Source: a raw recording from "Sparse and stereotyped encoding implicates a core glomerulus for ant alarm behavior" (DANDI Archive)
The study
The authors image odour-evoked calcium signals in the antennal lobe, the brain's first smell centre, of living clonal raider ants (Ooceraea biroi). They ask how alarm pheromones are represented across its glomeruli and how alike this is between individuals.

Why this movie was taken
It is one of many trials in the unilateral alarm pheromone set; other trials use other pheromones, doses and ants, and the collection includes general odorants and a paraffin oil control. It was not picked for what it shows. A worker 98-104 days into adulthood (ObirOrco-QF2, 15xQUAS-GCaMP6s, ie1-DsRed) received 0.75% 4-methyl-3-heptanol from 2.3 to 7.3 s. GCaMP6s in olfactory sensory neuron axons brightens as calcium rises. Right antennal lobe; up is lateral, right is anterior, though the picture may be rotated or mirrored. Left: fluorescence, dim planes brightened. Right: rise over the first two volumes, black 0% or less to white +150%; falls are not shown. Two-photon, 40 volumes about 1.2 s apart, 0-47.18 s; 0.385 µm per pixel. Maximum projection of 8 of 33 planes (35-140 µm deep), so depth is lost. Sideways shifts were cancelled per plane; depth drift and bleaching were not, and movement can cause speckle, patches or bright edges at right.

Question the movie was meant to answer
Does calcium in the sensory axons change around the odour, and if so where, when and for how long?

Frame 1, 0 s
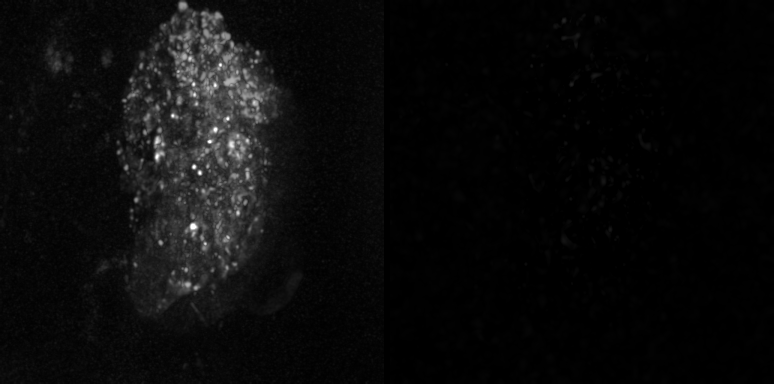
The sensory axons are at rest, about two seconds before the alarm pheromone arrives. Each olfactory sensory neuron in the antenna generally relies on one odorant receptor type, working with the co-receptor Orco, and sends its axon to the antennal lobe. In insects, axons sharing a receptor usually converge on one glomerulus, where they excite projection neurons and local interneurons. Clonal raider ants have about 500 glomeruli, so an odour can be encoded by which few become active.

When an odorant opens the receptor channels, spikes travel to the axon terminals and calcium enters through voltage-gated channels, triggering transmitter release. GCaMP6s reports that presynaptic calcium, with a decay slow enough to outlast the spikes. The pulse of 4-methyl-3-heptanol will test whether this input is widespread or confined to particular glomeruli.

For now, resting GCaMP6s outlines the lobe as a packed field of small rounded compartments, probably glomeruli superimposed across depth, densest toward the lateral end. The very bright specks may be indicator-rich varicosities or aggregates; brightness alone does not show they are active. The rise map has only faint flecks, as expected because this volume helps define the baseline, so it cannot exclude steady spontaneous firing.

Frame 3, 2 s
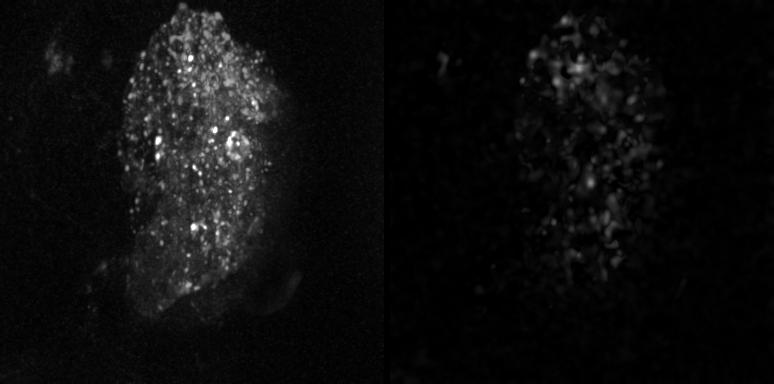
The lobe appears to have shifted in depth just as the pheromone valve opens, so this is not yet convincing evidence that the sensory axons have responded. The first two volumes match closely. In the third, which begins around odour onset, different bright varicosities appear near the lateral end, one rounded compartment on the anterior side gains a sharper bright rim, and the medial border changes outline, as if another layer of glomeruli had entered the sampled planes.

The rise map accordingly shows a mottled, mostly weak increase across nearly the whole lobe, and also in a patch of tissue outside it. Real presynaptic calcium entry should instead fill whole glomeruli and build over the next volumes as GCaMP6s integrates spikes. The somewhat stronger patches near the lateral end and one mid-lobe spot could include early input, but they cannot be separated from movement here. A contraction of muscle in the head or a haemolymph pulse could have moved the brain; whether the odour provoked it is unknown.

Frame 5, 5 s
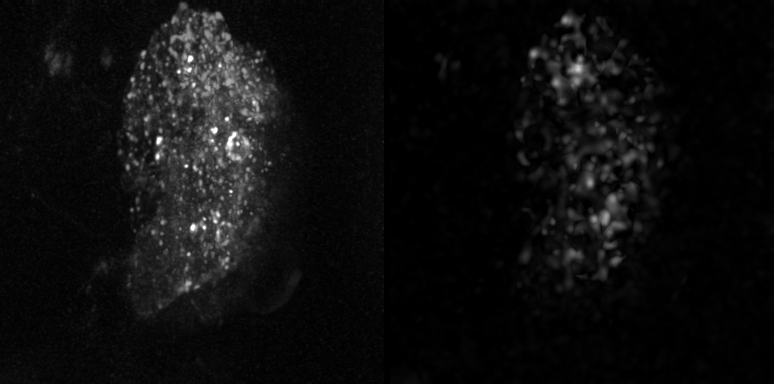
About halfway through the pheromone pulse, the sensory axons may be starting to carry odour-driven input, but the brain is still moving too much to be sure. Three places strengthen over successive volumes: the patch near the lateral end, the mid-lobe spot, and above all a cluster of a few rounded compartments in the anterior part of the medial half, where varicosities also look brighter in the fluorescence. A stepwise build-up in fixed places is what GCaMP6s would show if receptor neurons kept firing and calcium accumulated in their terminals.

However, weak rises have spread through most of the lobe, many as arcs and rims, including on the posterior side, which fits glomeruli sliding through the sampled depths better than receptor-specific input. These rises also began early: related work with this preparation used its first five volumes as baseline, before responses were typically detected (PMC11265976). The patch outside the lobe has faded while the lobe's rises grew, so they do not share one simple course. Input that stops with the odour should fade over several volumes; a displacement could persist, or reverse abruptly.

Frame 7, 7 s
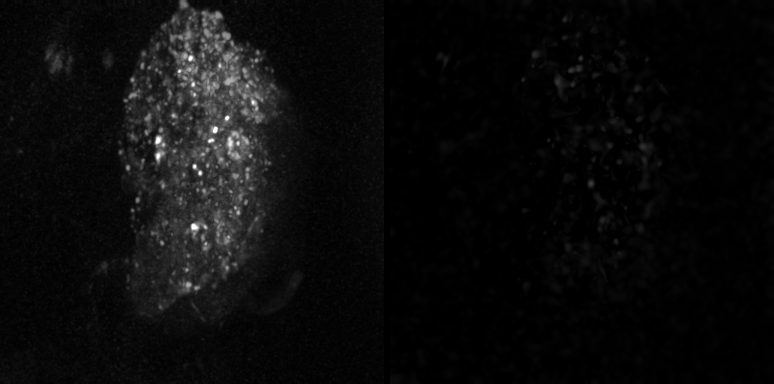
The lobe has probably moved back to near its starting depth as the pheromone valve closes, so most of the apparent activation was displacement, not calcium entering the sensory axons. The rises held through 6 s, then collapsed almost everywhere within one volume, arcs and rims included; part of the medial cluster fell from nearly 90% above baseline to under 10%. At the same time the varicosities changed: the anterior compartment's rim dulled, much of the medial cluster disappeared and the pair of bright specks present mid-lobe at rest reappeared. Calcium clearance and GCaMP6s unbinding would normally leave a fading tail in the same glomeruli, and would not swap one set of varicosities for another.

The three strengthening sites therefore lose most of their support as odour input. The ant may have tensed while smelling the odour, or haemolymph pressure may have moved the brain; a gust is less likely if the air flow was redirected rather than added, as in related work (PMC11265976). Faint rises remain mid-lobe, laterally and along the anterior edge. A late response is still possible, because several clear responses in other recordings of this set were only just beginning at this time.

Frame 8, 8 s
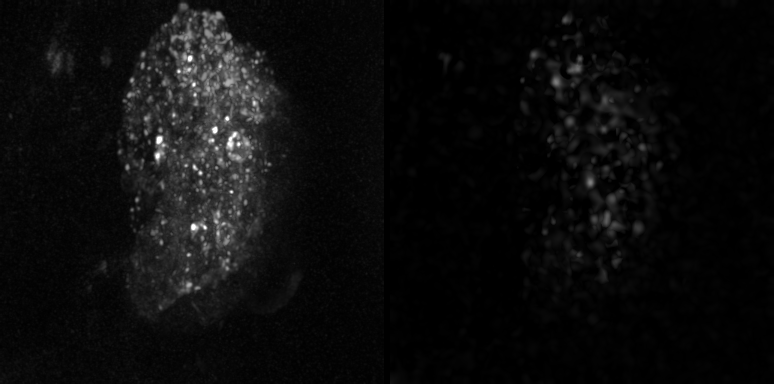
The brain has probably slipped again toward the depth it held during the pulse, so most of the rises returning about a second after the alarm pheromone ended are poor evidence of renewed calcium entry. The varicosities reverse part of their last change: the bright pair mid-lobe dims, while the anterior compartment's rim and the medial cluster brighten again. Presynaptic calcium in this many glomeruli would hardly vanish for one volume and then rebound without odour. The lateral patch, older mid-lobe spot and anterior-medial cluster are again among the strongest rises, so these may simply be the glomeruli whose brightness changes most with depth.

One compact mid-lobe spot, lateral to the older one, is different. It stayed at or below about 10% during the pulse, when the lobe was similarly displaced, and now jumps to nearly 40%. Clear odour responses in other recordings of this set mostly started between 6 and 9 s, so the timing would suit delayed input to one glomerulus. This is the best candidate so far, but it is weak, and movement between the same two volumes could also have brought it into view.

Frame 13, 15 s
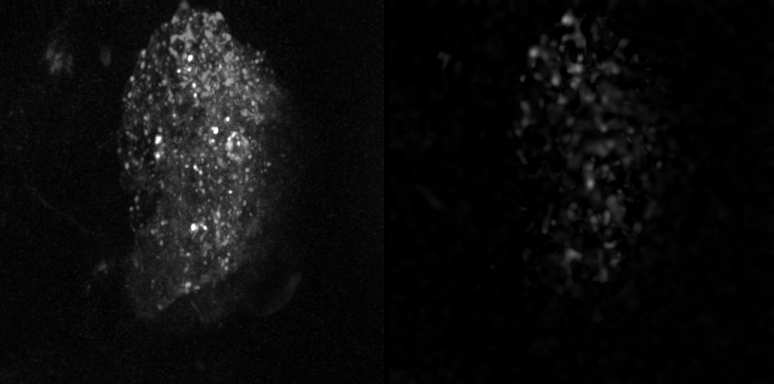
The lobe probably remains displaced in depth nearly 8 s after the alarm pheromone ended, so most of the persisting rises are unlikely to be calcium from the odour pulse. They strengthen at 10 s, dim together around 13 s and partly recover by 15 s, without the steady decline expected as terminals clear calcium and GCaMP6s releases it. The brain may be bobbing slightly about its new position, perhaps with haemolymph pumping.

A thin process in the tissue posterior to the lobe, barely visible before, emerges from about 11 s and is clear by 13 to 15 s. It may be a fine nerve branch or trachea, and its appearance suggests that the sampled depth is still drifting. Mid-lobe arcs also come and go.

The older mid-lobe spot and lateral patch stay in place without clear decay, which a lasting depth offset explains more simply than prolonged firing. The compact spot that appeared at 8 s instead fades, from about 40% near 10 s to about 25% at 15 s. That course would suit a small calcium response, though the bobbing keeps it uncertain.

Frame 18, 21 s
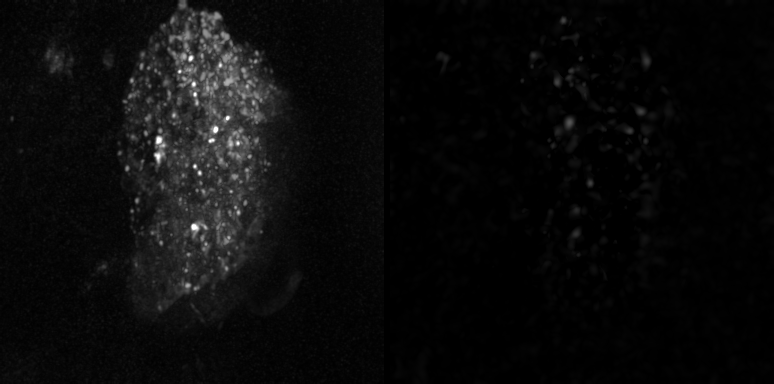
The lobe has probably snapped back toward its starting depth, more than 13 s after the alarm pheromone ended, so the long-lasting rises were mainly displacement rather than sustained calcium in the sensory axons. From 15 to 19 s the rises wavered without decaying, and the lateral patch and older mid-lobe spot were still strong at 19 s. Both then fell sharply within one volume along with nearly all the others, too abruptly and too widely for terminals clearing calcium and GCaMP6s releasing it. In that same step the anterior compartment's rim dulled and a posterior varicosity became longer and brighter, so different material is being sampled. This repeats the 7 s collapse and further weakens prolonged firing at those two sites. The thin posterior process had already faded by about 19 s, suggesting slow drift before the jump.

The compact mid-lobe spot that appeared at 8 s does the opposite. It had sunk to about 20% by 19 s and now doubles to about 40% while almost everything else collapses. Renewed firing in one glomerulus could do this, and so could a layer better seen from this depth. A second rise so long after the odour makes its first one harder to credit to the pheromone.

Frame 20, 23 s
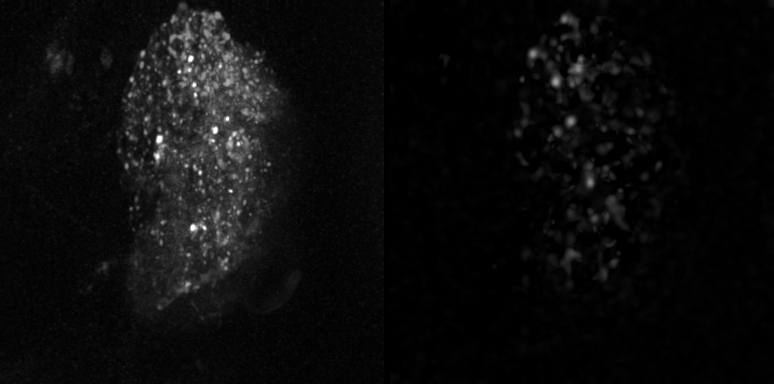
The lobe is probably slipping away from its starting depth once more, about 15 s after the alarm pheromone ended, so most of the returning rises are unlikely to be a new calcium response in the sensory axons. They come back over two volumes: a few compact mid-lobe spots strengthen first, then by 23 s patches and arcs appear through most of the lobe, including near the lateral end and in the medial half. Meanwhile one of the bright mid-lobe pair disappears, as it dimmed at 8 s, and rounded compartments near the lateral end gain clearer outlines, so other layers are probably entering the sampled planes.

This stepwise growth in fixed places, now without odour, shows that the build-up I noted at 5 s does not by itself indicate accumulating calcium. The compact spot that strengthened during the 21 s collapse climbs further, from about 40% to nearly 70%. Because it rose both when the lobe returned and when it slipped away, simple up-and-down motion explains it poorly; spontaneous firing in one glomerulus is possible, and tilt is not excluded.

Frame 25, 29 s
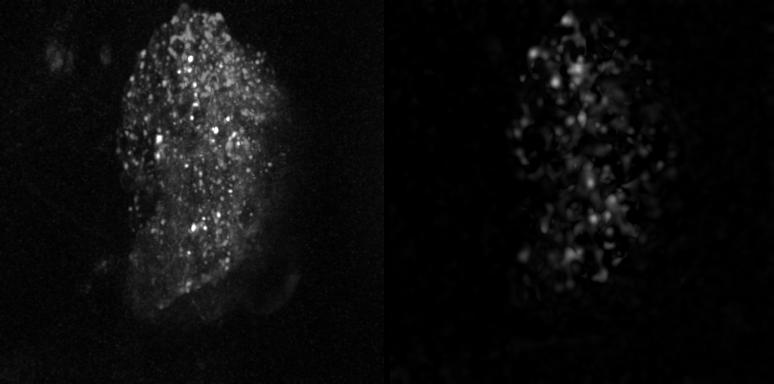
A few sensory axon terminals have probably fired on their own, about 18 s after the alarm pheromone ended. Between 24 and 25 s, three varicosities spread over about 9 µm, just anterior to the compact mid-lobe spot, brighten together from near nothing, and the strongest reaches about 80% above baseline at 27 s. No other site in the lobe gains comparably over those volumes, and the picture elsewhere changes little. All three are dimming by 29 s, so a rapid rise and slower decline at one place fit presynaptic calcium better than drift. A thin process briefly sliding into the sampled planes remains possible. The compact spot itself does not hand over to this neighbour; it only weakens gradually.

Meanwhile the lobe probably continues to settle away from its starting depth. From 25 to 29 s the widespread rises slowly strengthen in the lateral cluster, mid-lobe and medial half, which new layers entering the sampled planes explain more simply. The thin posterior process reappears at 25 s and again at 28 s, suggesting small bobbing. Broad bands across the anterior side at 24 s last one volume, too brief for typical GCaMP6s decay and more like a jolt during scanning.

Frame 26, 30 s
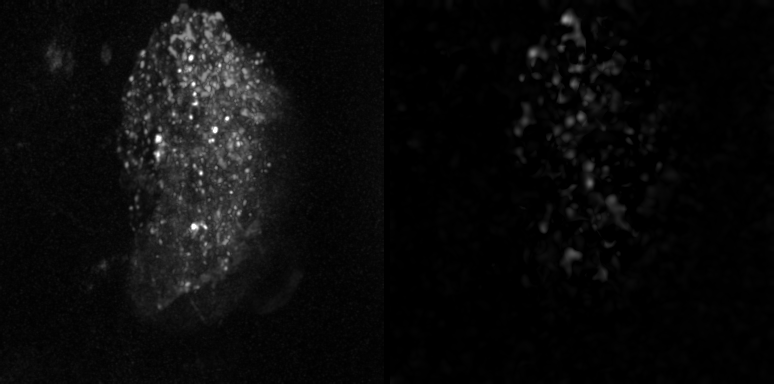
The lobe has probably moved part of the way back toward its starting depth, about 23 s after the alarm pheromone ended, so this widespread dimming is unlikely to be calcium clearing from the sensory axons. Within one volume the rises weaken across much of the lobe, and two compact spots in the medial half almost vanish. Meanwhile the anterior compartment's rim dulls further and the posterior varicosity lengthens, the same exchange that accompanied the 21 s collapse. Calcium decay alone should dim terminals without exchanging which varicosities are visible.

The return looks incomplete: rises persist near the lateral end, at a neighbouring pair of mid-lobe spots and at a medial patch. A smaller remaining depth offset would spare some sites and not others. The anterior member of the pair, the three varicosities that brightened together at 25 s, stays in view and has dimmed only moderately, continuing the decline it had already begun. That favours a local calcium signal fading through the movement, rather than a layer that came and went with it.

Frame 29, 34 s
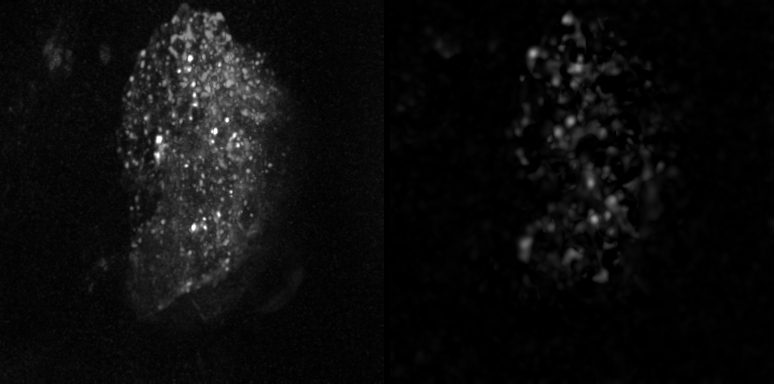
The lobe has probably bobbed closer to its starting depth and slipped away again, about 27 s after the alarm pheromone ended, so the returning rises are unlikely to be calcium entering the sensory axons. At 31 s the rises fade further near the lateral end and at the medial patch. They return by 33 s and strengthen at 34 s, while the anterior compartment's rim brightens again and varicosities of the medial cluster reappear. A new patch near the medial-posterior edge and a faint rise outside the lobe also suggest movement.

The mid-lobe pair behaves differently. The anterior spot keeps fading, from about 35% at 31 s to 25% at 34 s, whether the other rises fall or recover. A slow decline over roughly 10 s that ignores movement in both directions supports a calcium signal left by the burst at 25 s, probably prolonged by continued firing because GCaMP6s alone would clear sooner. The posterior spot jumps from about 40% to 70% at 31 s, when most rises fade, and then holds. It rose against the trend at 21 s too, so spontaneous firing there is plausible, although a layer seen best from this depth is not excluded.

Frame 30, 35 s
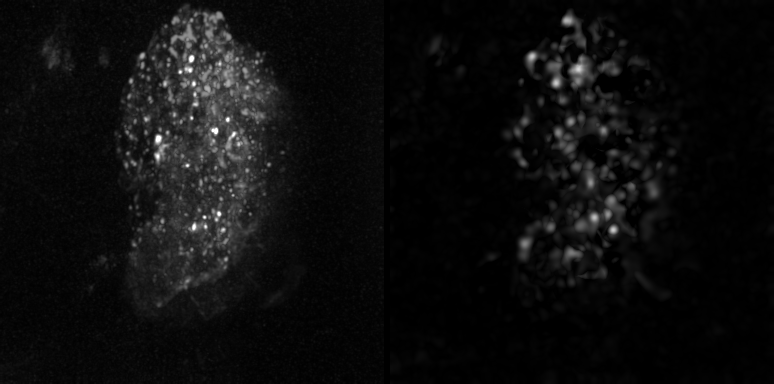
The lobe has probably slipped further from its starting depth than at any time so far, about 28 s after the alarm pheromone ended, so the broader rises are more likely new layers entering the sampled planes than calcium entering the sensory axons. Within one volume the rises strengthen near the lateral end and in many small patches through mid-lobe and the medial half, and the patch at the medial-posterior margin strengthens slightly as well. The pair of bright mid-lobe specks seen at rest has now gone, and a row of varicosities stands out in the medial cluster instead. The anterior compartment's rim changes little. Tissue outside the lobe changes too: a curved band appears beyond the medial-anterior margin. Odour-driven input to glomeruli would not explain that outside structure.

One compact spot in the medial half goes from faint to among the strongest. Spontaneous firing in one glomerulus could do this, since GCaMP6s can rise within a volume, but its brightening alongside the widespread change gives it no independent support. The slipping described at 34 s has therefore continued.

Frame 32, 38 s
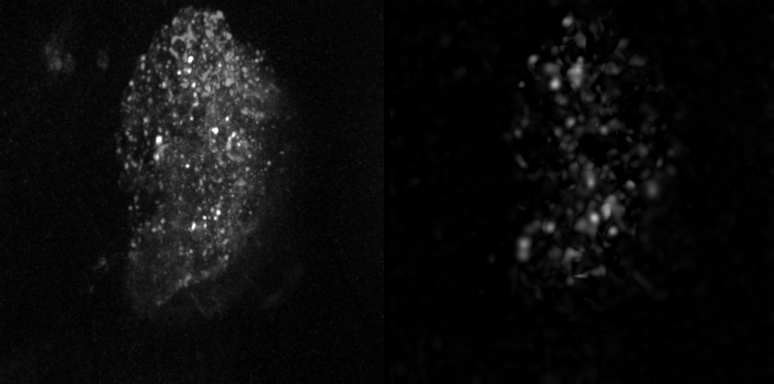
The lobe probably stays near the new depth it reached at 35 s, about 30 s after the alarm pheromone ended, with only a small adjustment. The rises weaken near the lateral end, along the posterior side and in many mid-lobe compartments, mostly within one volume at 36 s, and then hold at 38 s. The compact medial spot that surged at 35 s drops by about half at 36 s and partly recovers. Terminals clearing calcium should keep fading instead of stopping, so a slight shift or tilt is likelier. The curved band outside the medial-anterior margin also fades over these volumes, which favours movement.

This is not a return like those at 7 and 21 s: the resting pair of mid-lobe specks stays absent, the medial row of varicosities seen at 35 s remains, and the anterior compartment keeps its rim. The brain has probably settled in a different position.

One patch in the medial half runs against the trend, strengthening and changing shape at 38 s. Spontaneous firing in a glomerulus could build like this, but so could a slight tilt bringing a neighbouring layer into the sampled planes; one such rise, long after the odour, cannot decide between them.

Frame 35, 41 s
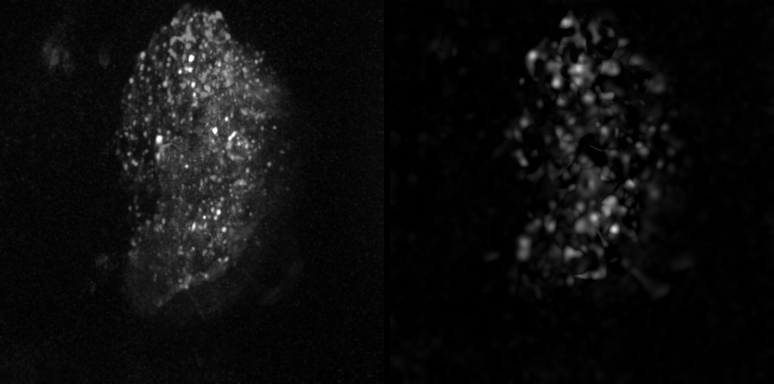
The lobe has probably slipped still further from its starting depth, about 34 s after the alarm pheromone ended, so the renewed rises are unlikely to be calcium entering the sensory axons. The rises change little at 39 s and soften near the lateral end at 40 s. Within the next volume they strengthen through much of the lobe, as in the earlier slips. The curved band outside the medial-anterior margin returns too, strengthening from 39 s, and odour input to glomeruli would not explain that.

Individual sites do not follow one course. The long-lasting mid-lobe spot holds to 40 s, then turns into a dim ring at 41 s while a neighbouring spot brightens; a diffuse patch at the anterior margin has already faded by 39 s. Changing calcium in one glomerulus could dim that spot, but a compact core giving way to a ring better fits a different slice through it. That strengthens the view that its persistence since 2 s came from depth and not from firing. Local spontaneous firing elsewhere remains possible.

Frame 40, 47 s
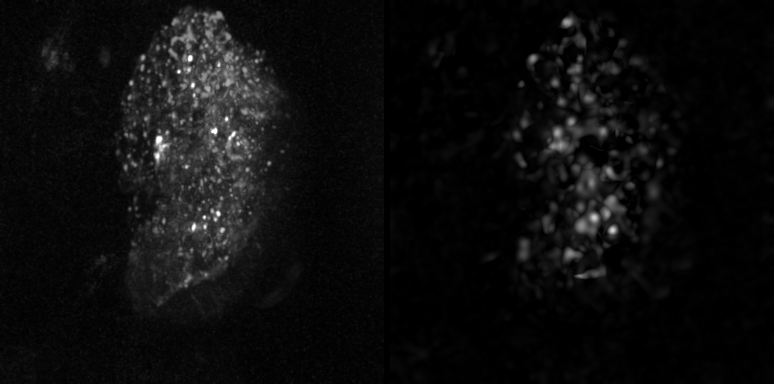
The lobe has probably eased at most slightly back toward its starting depth, about 40 s after the alarm pheromone ended, so this partial dimming is unlikely to be calcium clearing from the sensory axons. The rises change little until 44 s. From 45 to 47 s they weaken near the lateral end and along the posterior-medial edge, but hold in the medial half and strengthen mid-lobe, so a tilt may describe the movement better than a simple return. The curved band outside the medial-anterior margin fades and the posterior varicosity lengthens, as at 21 s and 30 s, yet the pair of specks seen mid-lobe at rest stays absent. Tissue outside the lobe also brightens briefly at 45 s.

One mid-lobe patch strengthens from 46 s. Spontaneous firing could do that, but the patch lies beside the lengthening varicosity, so a new layer is likelier. Two compact spots in the medial half persist throughout, without timing that links them to the odour.

The recording therefore ends with no convincing odour-locked calcium rise. The small mid-lobe rise at 8 s fits the timing of a delayed response, but the same spot rose again without odour; the burst at 25 s came too late to link to the pulse. Movement could have hidden another small or local response.

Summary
Olfactory sensory neurons carry odour signals from the antenna to glomeruli in the antennal lobe, where calcium entering their axon terminals triggers transmitter release and brightens GCaMP6s. Resting indicator outlined many packed compartments at 0 s. Around odour onset (2.3 s), weak rises appeared across most of the lobe, strengthened until 6 s, collapsed at 7 s and returned at 8 s. They then wavered without steady decay, collapsed again at 21 s, returned by 23 s and grew until 29 s. After a further dip at 30-31 s, the lobe reached a new position by 35 s and stayed near it, with smaller changes at 36, 41 and 45-47 s.

Different varicosities usually appeared or vanished at these steps, and tissue outside the lobe sometimes changed too. The lobe was therefore probably moving through the sampled depths, and these rises mainly report which axons were in view.

Two mid-lobe sites did not follow the movement. A compact spot appeared at 8 s, faded, then rose again at 21-23 and 31 s. Beside it, three varicosities brightened together at 25 s and faded over more than 10 s, the clearest calcium-like event in the movie, though long after the odour.

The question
The movie does not answer this clearly. It shows no convincing odour-locked calcium rise, so I cannot name responding glomeruli or a duration. Rises were already present at 2 s, earlier than most clear responses in other recordings of this set, which began between about 6 and 9 s. The abrupt 7 s collapse, 8 s rebound and 21-23 s repeat, with different varicosities coming into view, fit displacement better than calcium entry.

The best candidate is the compact mid-lobe spot, which went from about 3% to nearly 40% at 8 s and sank to about 20% by 19 s. Its timing would suit a delayed response, but it recurred twice without odour. Strong responses in other recordings reached the top of the map's scale and lasted over 10 s; none like that is apparent here. A small response could be hidden by movement or lie in the 25 planes left out. Related work in this ant found that only a small fraction of the roughly 500 glomeruli respond to alarm pheromones, even at a much higher dose (PMC11265976).

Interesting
1. The first displacement came near odour onset, then others recurred irregularly. In one other trial of this ant the largest jolt also came at that moment; in another there was none. The ant may have tensed or changed haemolymph pumping, or the coincidence may be chance. Movement is likely; its link to odour is very uncertain. Repeated pheromone, paraffin oil and no-odour trials, with body movement filmed, would test it.

2. An anterior compartment showed a bright rim around a dimmer centre, clearest from 2 to 6 s. In honeybee workers, labelled sensory axons branch mainly in the outer region of each glomerulus (PMC4148592), so this could be one glomerulus's input shell; a ring of separate varicosities is also possible. My confidence is moderate to low. High-resolution stacks with synaptic and neuropil labels would decide.

3. Some sensory axons may fire without odour. The three varicosities at 25 s rose within a volume or two and kept fading while the lobe moved back and then away, which drift explains poorly. The compact spot beside them rose against the general trend at 21 and 31 s, with weaker support because depth could matter. My confidence is moderate for the first and low for the second. Imaging against a calcium-insensitive axon marker, before and after silencing the antennal nerve, would test both.

